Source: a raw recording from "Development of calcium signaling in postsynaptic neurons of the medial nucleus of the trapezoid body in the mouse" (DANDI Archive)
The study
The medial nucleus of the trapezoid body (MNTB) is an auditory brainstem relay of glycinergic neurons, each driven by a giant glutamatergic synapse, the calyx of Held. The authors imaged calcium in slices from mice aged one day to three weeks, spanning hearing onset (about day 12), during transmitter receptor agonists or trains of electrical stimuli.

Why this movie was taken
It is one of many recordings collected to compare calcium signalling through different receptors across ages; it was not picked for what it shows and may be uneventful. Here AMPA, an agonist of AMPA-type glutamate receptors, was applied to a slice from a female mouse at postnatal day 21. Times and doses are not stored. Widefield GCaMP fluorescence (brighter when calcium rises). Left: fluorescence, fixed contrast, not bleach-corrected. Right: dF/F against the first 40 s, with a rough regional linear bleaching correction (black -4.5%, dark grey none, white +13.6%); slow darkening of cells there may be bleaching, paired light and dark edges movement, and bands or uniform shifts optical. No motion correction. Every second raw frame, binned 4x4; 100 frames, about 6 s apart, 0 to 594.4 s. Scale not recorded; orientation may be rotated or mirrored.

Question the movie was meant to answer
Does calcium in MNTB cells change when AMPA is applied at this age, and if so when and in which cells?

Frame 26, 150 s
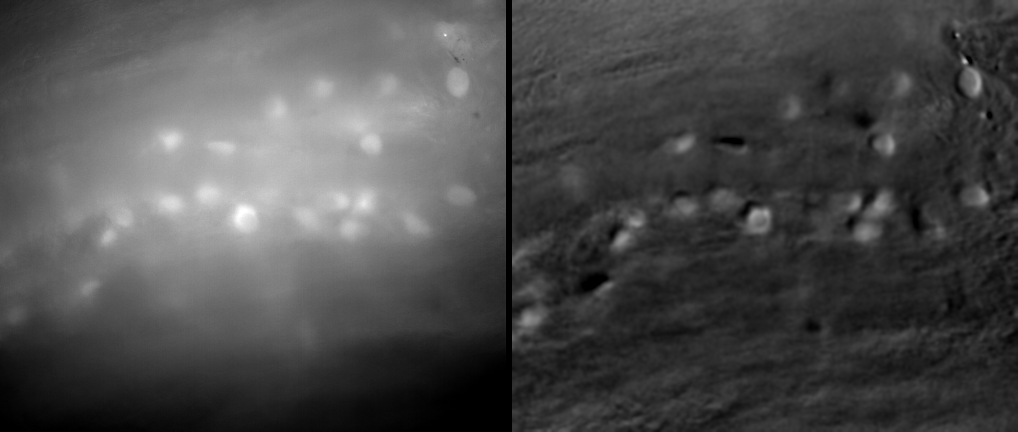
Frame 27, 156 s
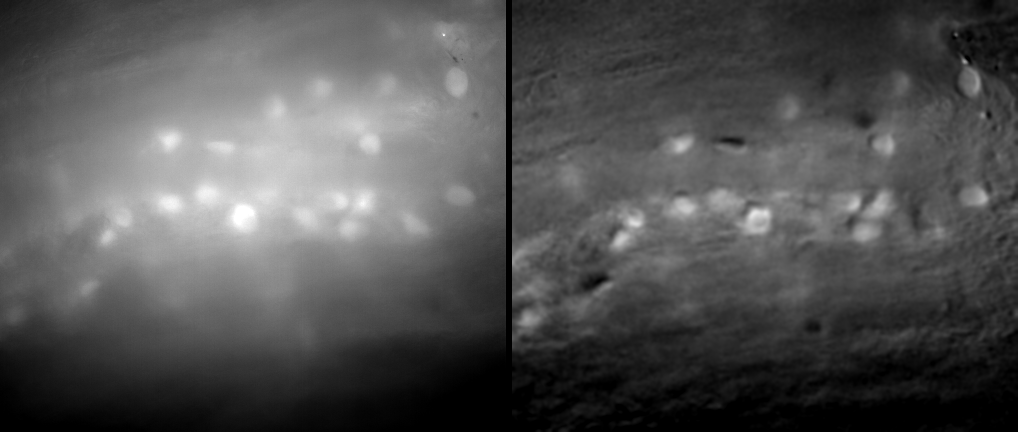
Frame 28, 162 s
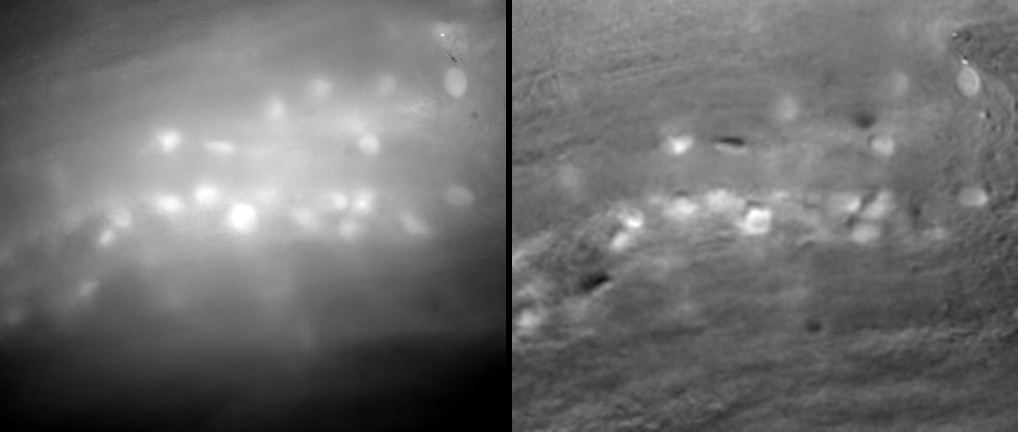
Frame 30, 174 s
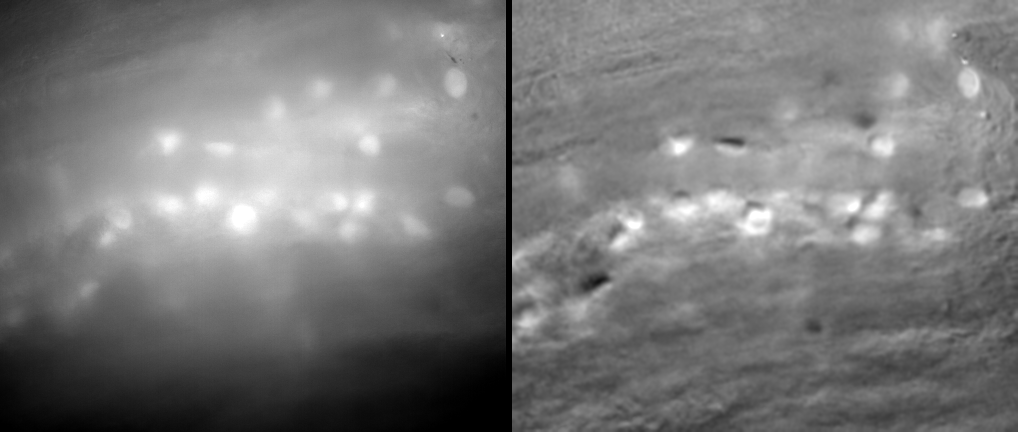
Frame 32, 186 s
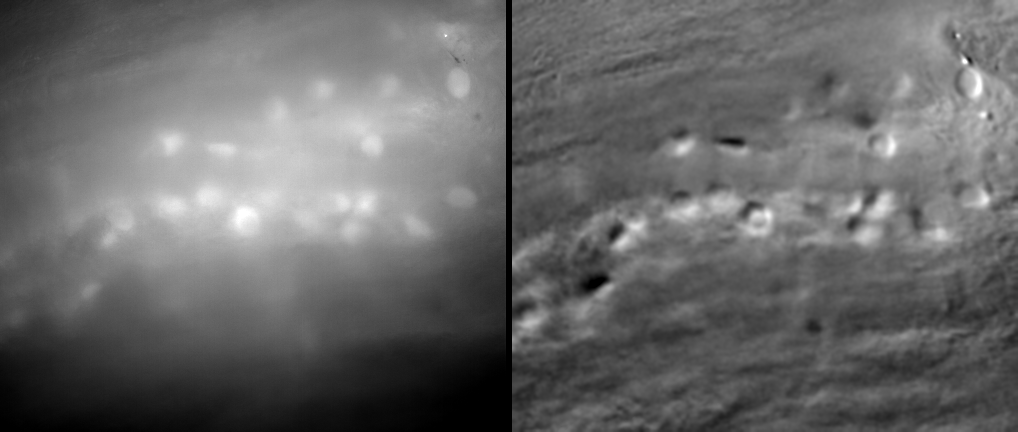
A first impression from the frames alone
Hearing-age (P21) MNTB neurons still give a shared, self-terminating calcium rise during AMPA application. Seen: most somata that could be followed brighten as whole bodies between 144 and 150 s, while existing displacement rims stay in place. They stay high until about 174 s and mostly return to earlier contrast with the tissue by 210-240 s. Established: strong potassium conductances, receptor desensitisation and buffering could have made the mature response small or absent. Inference: enough AMPA drive remains at this age to raise somatic calcium, through permeable receptors, voltage-gated channels or both. It is the one convincing event and answers the question, but it is not unexpected.

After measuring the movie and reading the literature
Three-week-old auditory neurons brighten together under AMPA
In one brain slice from a 21-day-old mouse, 15 of 20 tracked auditory neurons showed a calcium signal beginning within the same six seconds during an AMPA recording, a response the source paper already describes; why the signal then faded cannot be told from this movie.

What could not be tested: this session has no vehicle or DNQX recording, and the times and dose of AMPA are not stored in the file. The cause is therefore inherited from the source paper.

MNTB neurons are driven by AMPA receptors at the calyx of Held, and the movie asks whether AMPA still raises their calcium at three weeks. Fifteen of 20 tracked somata step up in a single sample between 144 and 150 s, after registration and subtraction of a local ring. Five of 20 do not, so 'most followed somata' is right and 'all' would be wrong. Background patches do not step (317, 99th percentile 0.010 against cell peaks of 0.024-0.050), no automatic ROI crossed threshold in frames 9-22, and focus is steady. A calcium rise is the best explanation.

Could processing have produced it? Not the dF/F panel or its bleaching correction, since I measured the left panel. Only every second raw frame, binned and reduced to 8 bits, is available: onsets closer than about 6 s cannot be ordered, and clipping distorts the brightest cell at the peak. Neither makes a step in 15 somata and none in five neighbours.

A rise repeats in four of four other AMPA movies in 26-43% of ROIs, background 0.7-2.7%, but the sharp common onset repeats only in the same subject's second slice. The 100 Hz movie shows none, a weak negative because no evoked response was detected there either.

The reader's 'self-terminating' is not supported. Eleven of 15 responders are back at pre-event contrast by 192-234 s, but washout cannot be excluded. I considered that cells swell and dilute their indicator. Three well-outlined cells do enlarge, yet enlargement also appears in two of four measurable non-responders, sinking contrast is as common in non-responders (three of five) as in responders (six of 15), and summed-signal results depend on the mask. Swelling is a lead, not an explanation. Late single-cell rises are likewise unproved, since drift and a field-wide light change coincide with some.

The source paper reports the finding: 100 uM AMPA responses persist at P21, reduced but relatively strong, and are largely abolished by DNQX (Fig. 2 caption). It also attributes the mature response partly to absent desensitisation. Nothing about the rise is new. The route of calcium entry, which the reader rightly left open, is untested here. A useful next step is to measure soma size in the raw P21 recordings beside vehicle slices.

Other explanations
1. Lamp or exposure change: would leave the soma/ring ratio unchanged; 5 of 20 somata and 317 patches show no step. 0.01. 2. Focus or displacement at onset: focus measures steady, soma radius steady through frame 25 and nearly so at the peak (up to 0.5 px in clear cells). 0.02. 3. Calcium rise not caused by AMPA (perfusion change, spontaneous): no vehicle movie; about 0.05-0.1. For the fall: 4. washout of a limited application, 0.4 as main cause. 5. true recovery with agonist present, 0.3; the paper cites absent AMPA-receptor desensitisation at mature calyces. 6. dilution by swelling contributes materially, 0.4, lowered because enlargement and sinking contrast also occur in non-responders (2 of 4; 3 of 5) and the integrated-signal test depends on the mask. Late second rises: drift or field-wide light change at least as likely as calcium.

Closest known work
Nearest, opened: PMC13679670, the source paper: same drug, preparation, age and response; it has the DNQX control this session lacks. Left as new: nothing about the rise itself; only unproved leads on cell enlargement and late rises. PMC8536653 (opened in passages): review, NMDA and domoic acid swell slice neurons without spreading depolarisation; other neurons and agonists. PMC9313431 (opened in passages): delayed calcium deregulation at stochastic times in single cultured cortical neurons under glutamate; culture, NMDA-receptor driven. PMC11423184 (opened in passages): chloride-dependent swelling of slice neurons under veratridine. PMC8416103 (abstract opening only).

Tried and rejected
Gamma recovered as 1/1.2 (slope 1.00 against the dF/F panel). Dilution as the explanation of the decay: integrated signal falls more slowly than centre contrast in 3 of 3 main-movie cells tried (frame 37: 1.46/0.86, 1.16/0.66, 1.37/0.63), but the oval cell gives 1.0 or 1.75 at frame 61 depending on mask radius, and l8 is back to 1.0; not decisive. Integrated signal in 3 non-responders drifts down to 0.80-0.91 by frame 61. Late rises: 10 of 20 main cells pass 0.006 late against 1 of 20 in a shorter baseline window (11 lags against 52), so the comparison is unequal; u6 and l4 rise together with a field-wide light increase; other movies' baselines also pass often (10/52, 13/60, 18/60, 6/60). Half-contrast areas were unstable in crowded cells. Two cells in rec_16244189 lose contrast abruptly, one from 0.086 to 0 from frame 37; neither had shown a clear AMPA step, so no link to the response. Searches found no direct match for AMPA swelling in MNTB.

